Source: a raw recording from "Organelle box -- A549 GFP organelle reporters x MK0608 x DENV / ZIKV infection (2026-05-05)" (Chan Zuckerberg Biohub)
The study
Live A549 human lung adenocarcinoma cells carrying one GFP organelle marker and one mCherry virus reporter are filmed with or without dengue (DENV) or Zika virus, in MK-0608 (an inhibitor of viral genome replication) or its solvent DMSO.

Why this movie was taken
It is one of 16 fields of an uninfected well given 30 µM MK-0608; uninfected DMSO fields (well B2) are the vehicle comparison. Top left: GFP-SEC61B, endoplasmic reticulum. Top right: label-free phase, one plane. Bottom left: mCherry pAL40, a DENV infection sensor; from general knowledge, such sensors are anchored in the endoplasmic reticulum and move to the nucleus when cut by the viral protease. Bottom right: merge, GFP green, mCherry magenta. Spinning-disk confocal; GFP is a maximum projection that may not span the whole cell depth. 0.353 µm per pixel. Four frames, at 0, 6, 12 and 18 h after the first, so cells can move, divide or detach unseen between them. Contrast is fixed, gamma 0.7, and the brightest parts can saturate; bleaching, drift and focus are uncorrected. Fields of a well may overlap and are not independent replicates. Not chosen for its content; may be uneventful.

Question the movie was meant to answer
Without virus but with MK-0608, do the cells, the endoplasmic reticulum marker or the sensor's distribution change over 18 h, and if so how?

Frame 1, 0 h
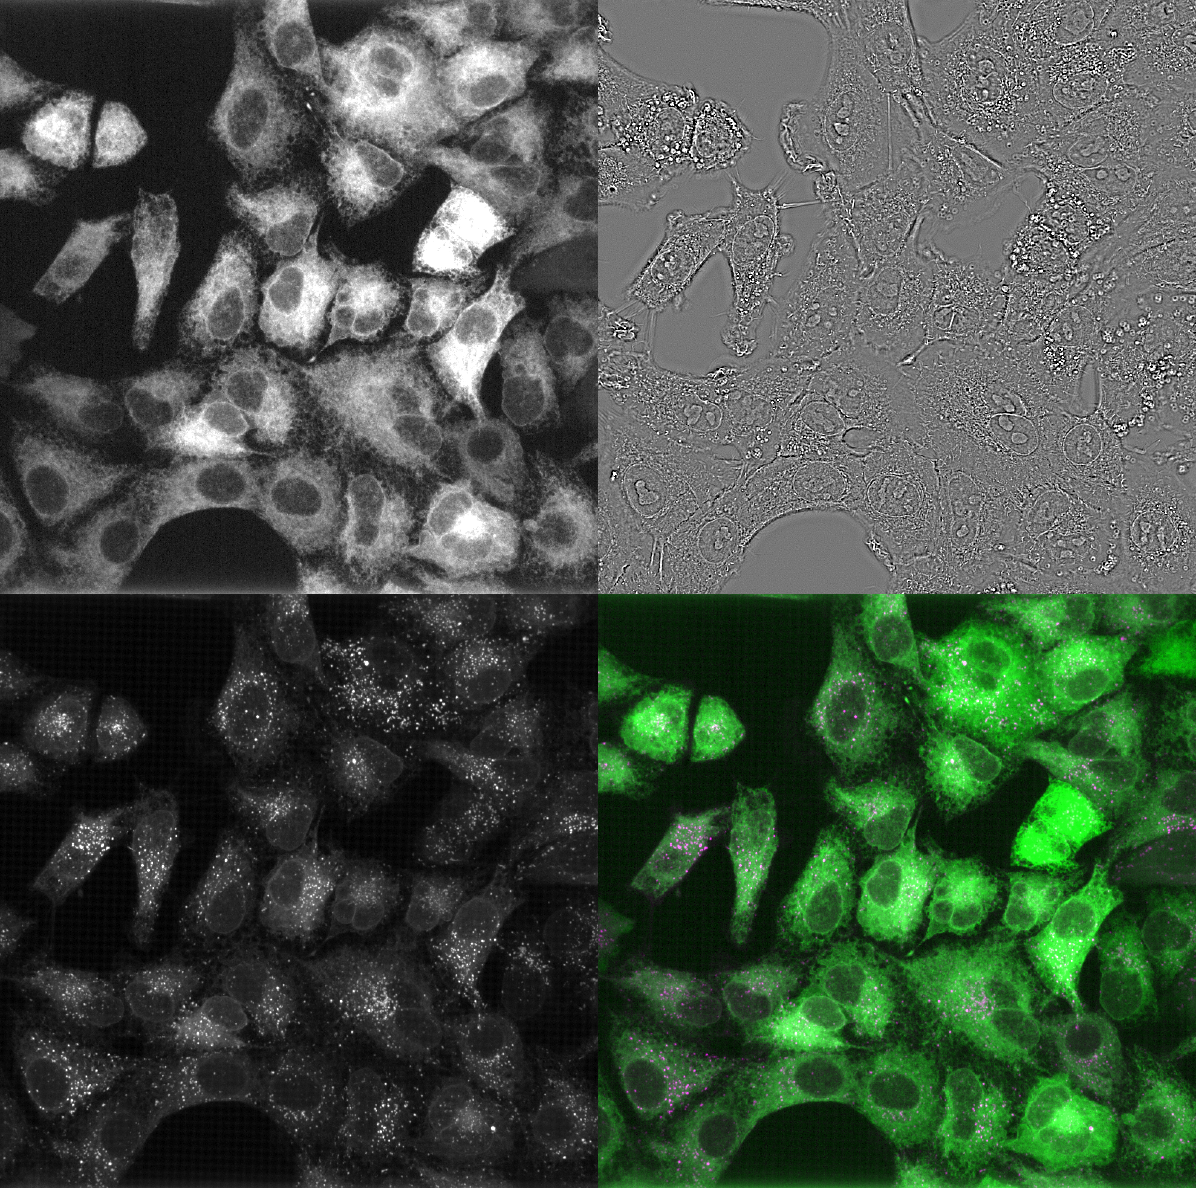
These A549 cells make an endoplasmic reticulum (ER) that is continuous with the nuclear envelope and spreads outward as sheets and tubules. SEC61B, a subunit of the translocon that threads new proteins into the ER, marks it: dense around the nucleus, lacy at the thin cell edges, with a rim around each dark nucleus. Flaviviruses replicate on this membrane, and the sensor is probably tethered there until viral protease frees its mCherry to enter the nucleus. With no virus, the sensor should stay uncut. MK-0608, a nucleoside analogue aimed at the viral polymerase, has no viral target here, so the test is whether it disturbs the host cell or the sensor by itself.

At this first time point the cells are spread and attached, forming a patchy, incomplete layer with clear nucleoli in phase. SEC61B level varies widely from cell to cell, probably through uneven expression, and the brightest cells may be saturated. Two closely apposed cells across a straight cleft could be recent sisters. The sensor gives a faint cytoplasmic and nuclear-rim signal, with nuclei mostly dark, consistent with uncut reporter. Its many bright cytoplasmic puncta are possibly lysosomes, where mCherry resists degradation. A few cells are rich in refractile vesicles. This is the baseline; a drug effect cannot be judged from it alone.

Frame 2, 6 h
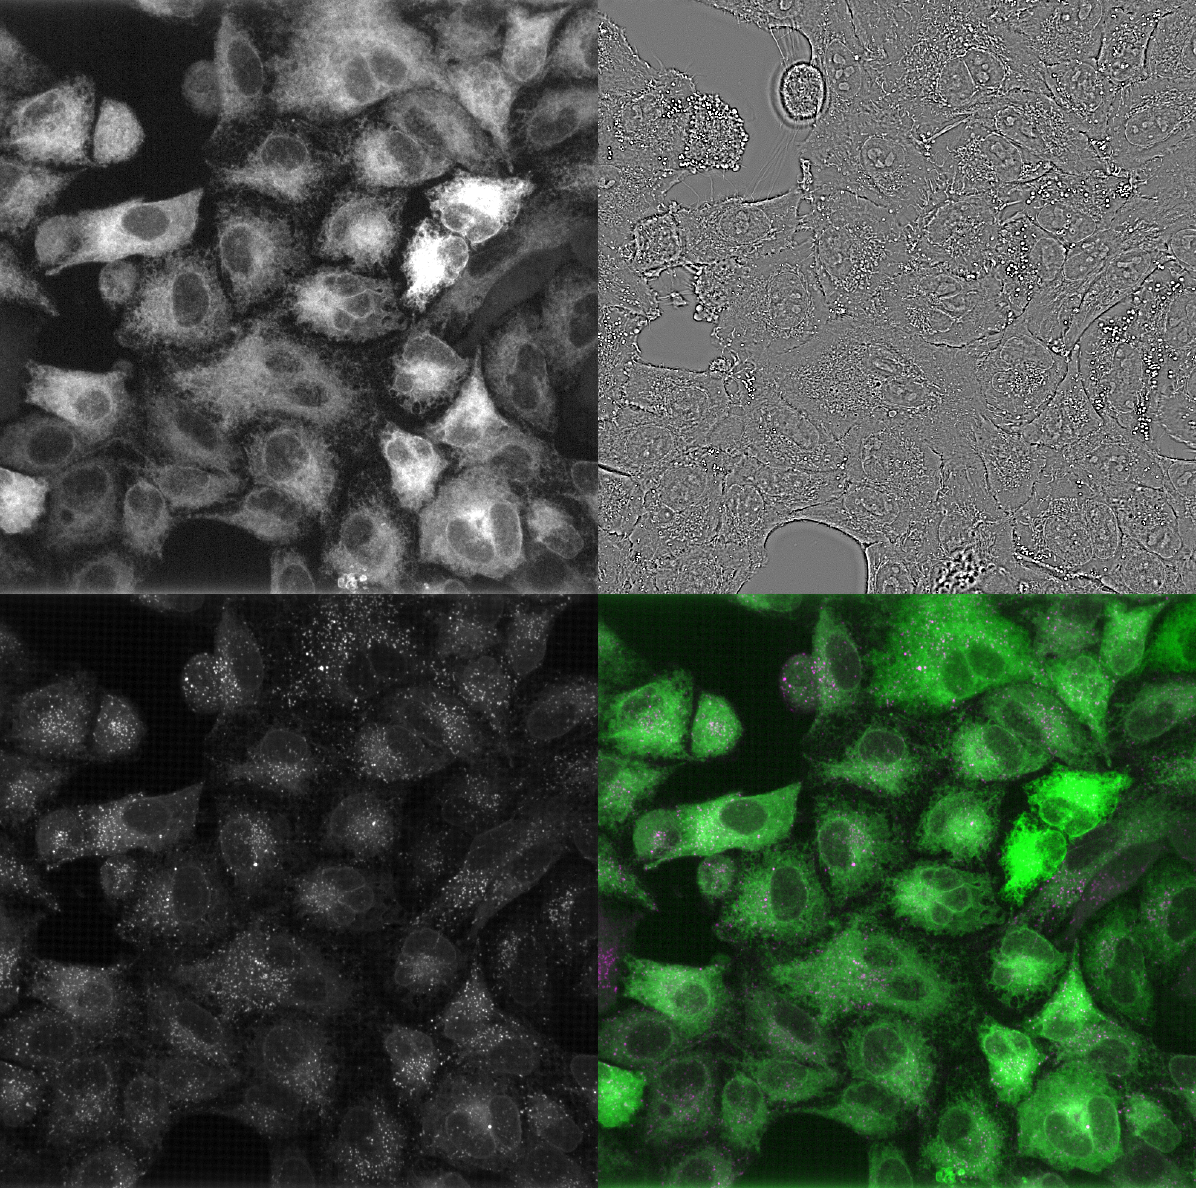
The A549 cells are still migrating and spreading, and their ER reshapes with them. They have advanced into much of the large gap and narrowed the small rounded one, with thin margins in phase. SEC61B still outlines nuclei and reaches spread edges as fine lace, so the ER shows no general collapse.

The brightest SEC61B territory has opened into two flatter cells joined at their nuclear ends. Phase already showed a boundary between two cells there at 0 h, so they have spread apart rather than divided in this interval. Beside the large gap, one cell has rounded up on long retraction fibres; it lacks a clear nuclear rim, and its sensor puncta ring a dimmer centre, which suggests mitosis, though detachment or death is possible. Where two narrow cells crossed that gap at 0 h, a long cell now lies with two small compact ones, perhaps recent daughters or cells losing adhesion. Of the cleft-separated pair, one member has spread while the other stays compact. At the field's edge, SEC61B-positive round bodies over refractile material may be a blebbing, dying cell.

The sensor keeps its puncta and faint nuclear rims, and nuclei stay at about half the perinuclear level, as at 0 h and as expected without viral protease. Nothing yet points to drug toxicity.

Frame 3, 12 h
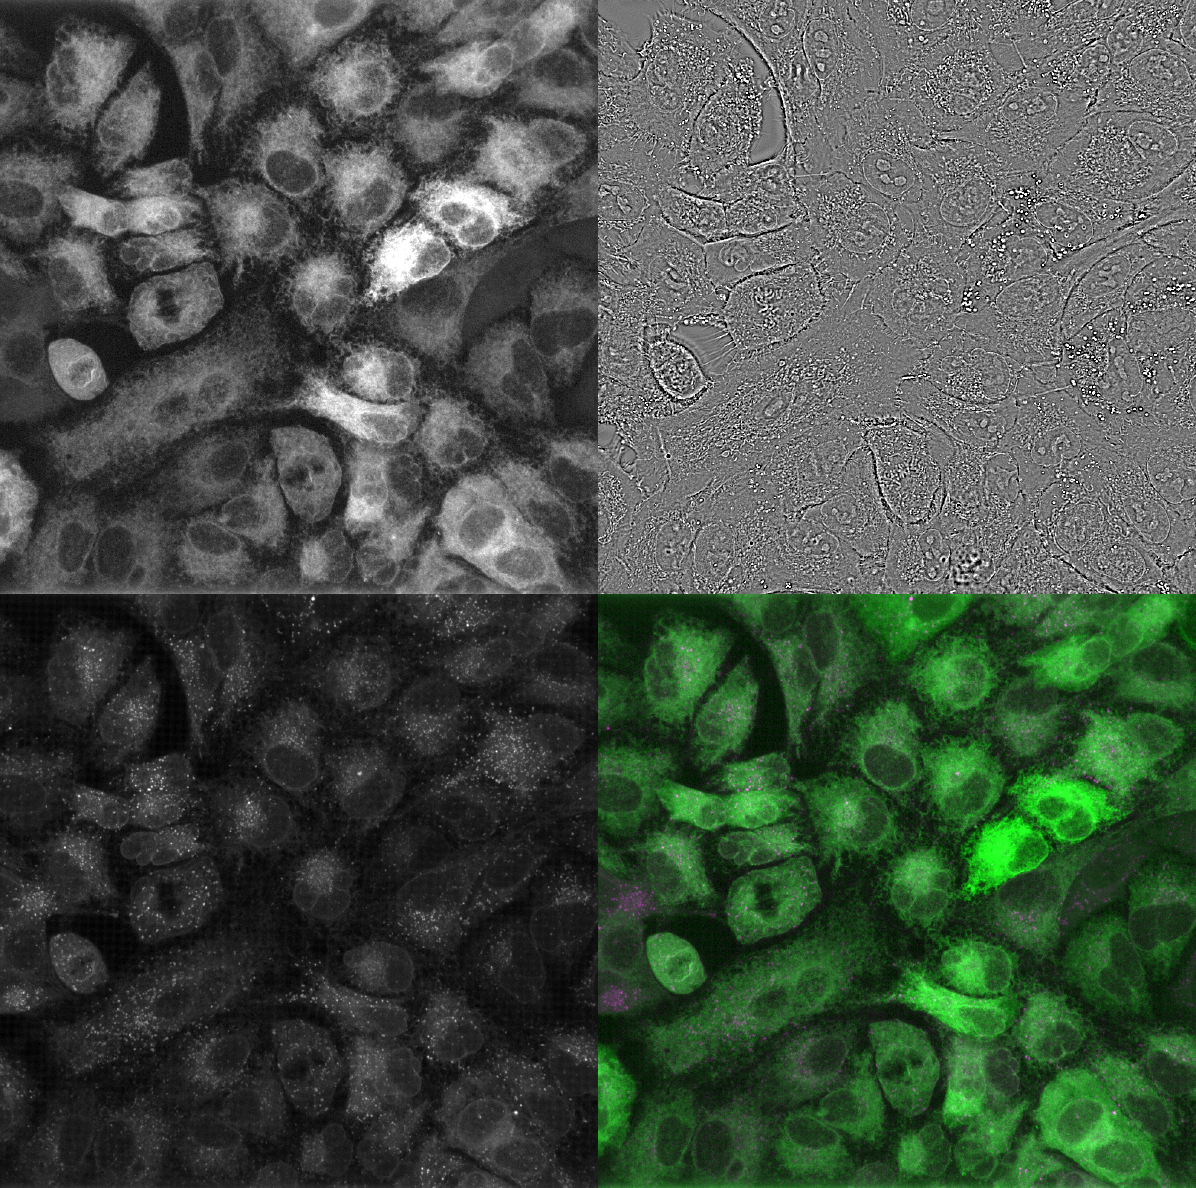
The A549 cells are still proliferating and closing their layer. Two cells have lost the smooth SEC61B nuclear rim. In one, the ER surrounds a dark bar resembling a metaphase plate seen edge-on; in the other it surrounds irregular dark patches, probably condensed chromosomes after nuclear envelope breakdown. A third, compact and bright on retraction fibres, still has a thick SEC61B membrane along part of its nuclear region, so it may be entering or leaving mitosis, or only poorly spread. Catching several at once could mean normal cycling or slowed mitosis; one frame cannot tell.

The 6 h rounded cell is gone from its place, where flat cells now line the gap; it may have divided or respread. The small rounded gap has closed. The large one is reduced to a crescent and a pocket beside the compact cell, and narrow cells, at least one with a lobed nucleus, are stacked where it was open. Migration and spreading therefore continue, while most interphase cells keep their perinuclear ER and peripheral lace.

The sensor's brightest puncta are dimmer, yet puncta are as numerous per cell area as before and the average sensor signal has not fallen. Turnover, focus or preferential bleaching of long-lived puncta could explain this. No intact nucleus fills with mCherry, so there is still no sign of sensor cleavage or general drug toxicity.

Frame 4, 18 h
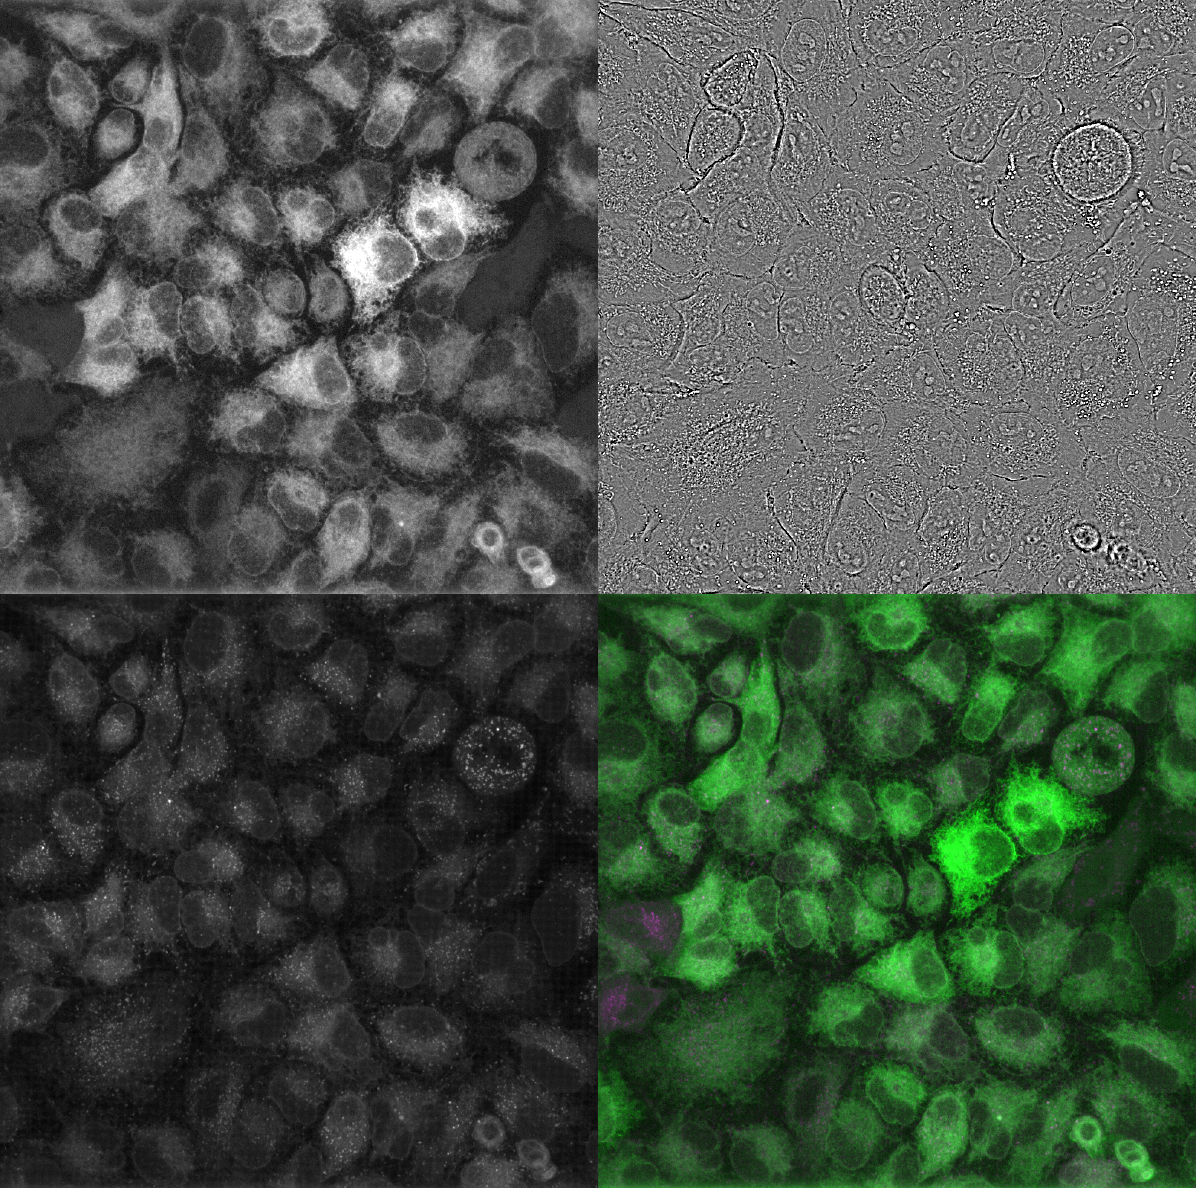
The A549 cells have packed into a nearly continuous layer of smaller, more numerous cells, with both earlier gaps filled; roughly 65 cells now occupy a field that held about 44 at 0 h. Division and inward migration could both contribute. None of the three compact or mitotic cells seen at 12 h is still in that state. Smaller interphase cells occupy their places, including a mirrored pair at the compact cell's former site that may be daughters. This argues against lasting mitotic arrest, though the divisions themselves went unseen.

A large round cell about 29 µm across, beside the brightest pair, is newly mitotic: its ER and sensor puncta surround a dark, irregular chromosome region without a nuclear rim. Two small cells across a narrow cleft near the centre are probably recent sisters, and two more compact cells sit where the large gap closed. Ring-like SEC61B bodies over refractile material are probably dead or dying cells, but death stays sporadic.

Most interphase ER keeps its nuclear rims and lace. Sensor puncta remain as dense as at 0 h, but the brightest are less than half as bright, while the average signal over the cells has not fallen. The puncta have thus lost prominence against the diffuse signal, rather than the whole reporter fading. Nuclei still hold only about half the perinuclear sensor level, giving no sign of cleavage. Over 18 h, MK-0608 causes no obvious disruption; subtle effects need the DMSO comparison.

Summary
These A549 cells maintain an ER that is continuous with the nuclear envelope, marked by SEC61B as perinuclear sheets, nuclear rims and peripheral lace. The virus sensor, probably ER-anchored, should stay out of the nucleus unless viral protease cuts it; a related ER-anchored reporter moved to the nucleus from about 8 h after DENV infection (PMC9640912). At 0 h the cells form an incomplete layer, with faint cytoplasmic sensor, nuclear rims and many puncta. By 6 h they have migrated and spread into open space, and one has rounded up on retraction fibres. At 12 h two cells lack a smooth nuclear rim and their ER surrounds a dark core, which indicates probable mitosis; a third is compact. The smaller gap has closed. By 18 h none of the three remains in that state, about 65 cells fill a field that held about 44, and another large round cell is mitotic. Migration and probably division together close the layer, though no division is seen through to daughters here. Most interphase ER keeps its organisation, and a few ring-like bodies suggest sporadic death.

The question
The cells change: they spread, enter mitosis and become crowded (0 to 18 h). Three DMSO fields do likewise, closing their gaps and containing rounded, probably mitotic cells, so these changes need no drug. Another MK-0608 field holds a cell in cytokinesis at 12 h, so treated cells can reach that stage. The ER remodels with cell shape and mitosis, but most interphase cells keep rims and lace in all four frames, as with DMSO. The sensor does not enter nuclei: in sampled cells they stay at about half the perinuclear level (0.53 at 0 h, 0.57 at 18 h). Its brightest puncta lose about 60% of their contrast, while puncta density and average signal over the cells do not fall. The brightest puncta also weaken in the DMSO fields, by about 20 to 30%, and in two other MK-0608 fields by a similar 20 to 30%. The direction is therefore not drug-specific, and this field, the most crowded examined, is the extreme. MK-0608 causes no obvious disruption or sensor activation here, in line with a half-toxic dose above 357 µM in Vero cells (PMC4862633). Small effects on growth or mitotic timing remain unresolved, because the wells are single, the starting densities differ and frames are 6 h apart.

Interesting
1. The mitotic cell at 18 h has puncta about twice as bright as those elsewhere, and the metaphase-like cell at 12 h shows a similar excess. Rounding may bring more puncta into focus or stack them in a taller cell, so bleaching alone may not explain the dimming elsewhere. Preferential bleaching of long-lived puncta while new diffuse sensor is made also remains possible. Confidence is low; z-stacks, a lysosome dye and an illumination control would test this.

2. Several cells appear to hold two or more nuclei or nuclear lobes. They include one large cell with dense ER between its nuclei (0 to 12 h), and a very large spread cell that apparently migrates across the field over the same period. At 18 h a hazy, spread cell lies near its last position, but its nuclei cannot be resolved. Some are present at the first frame, and DMSO cells show paired or lobed nuclei too, so the drug need not be the cause. They could reflect failed cytokinesis or lobed nuclei. Confidence is moderate, because overlapping cells can mimic this; DNA and membrane dyes with counts against DMSO would resolve it.

3. SEC61B level seems stable within cells but very uneven between them. The brightest pair stays bright from 0 to 18 h with only weak sensor, while other cells show sensor with little SEC61B; DMSO fields contain both types as well. This suggests persistent, independent expression of the two reporters, possibly from silencing, and not a drug effect. Confidence is moderate; lineage tracking with frequent imaging, and sorting bright and dim cells, would test inheritance.

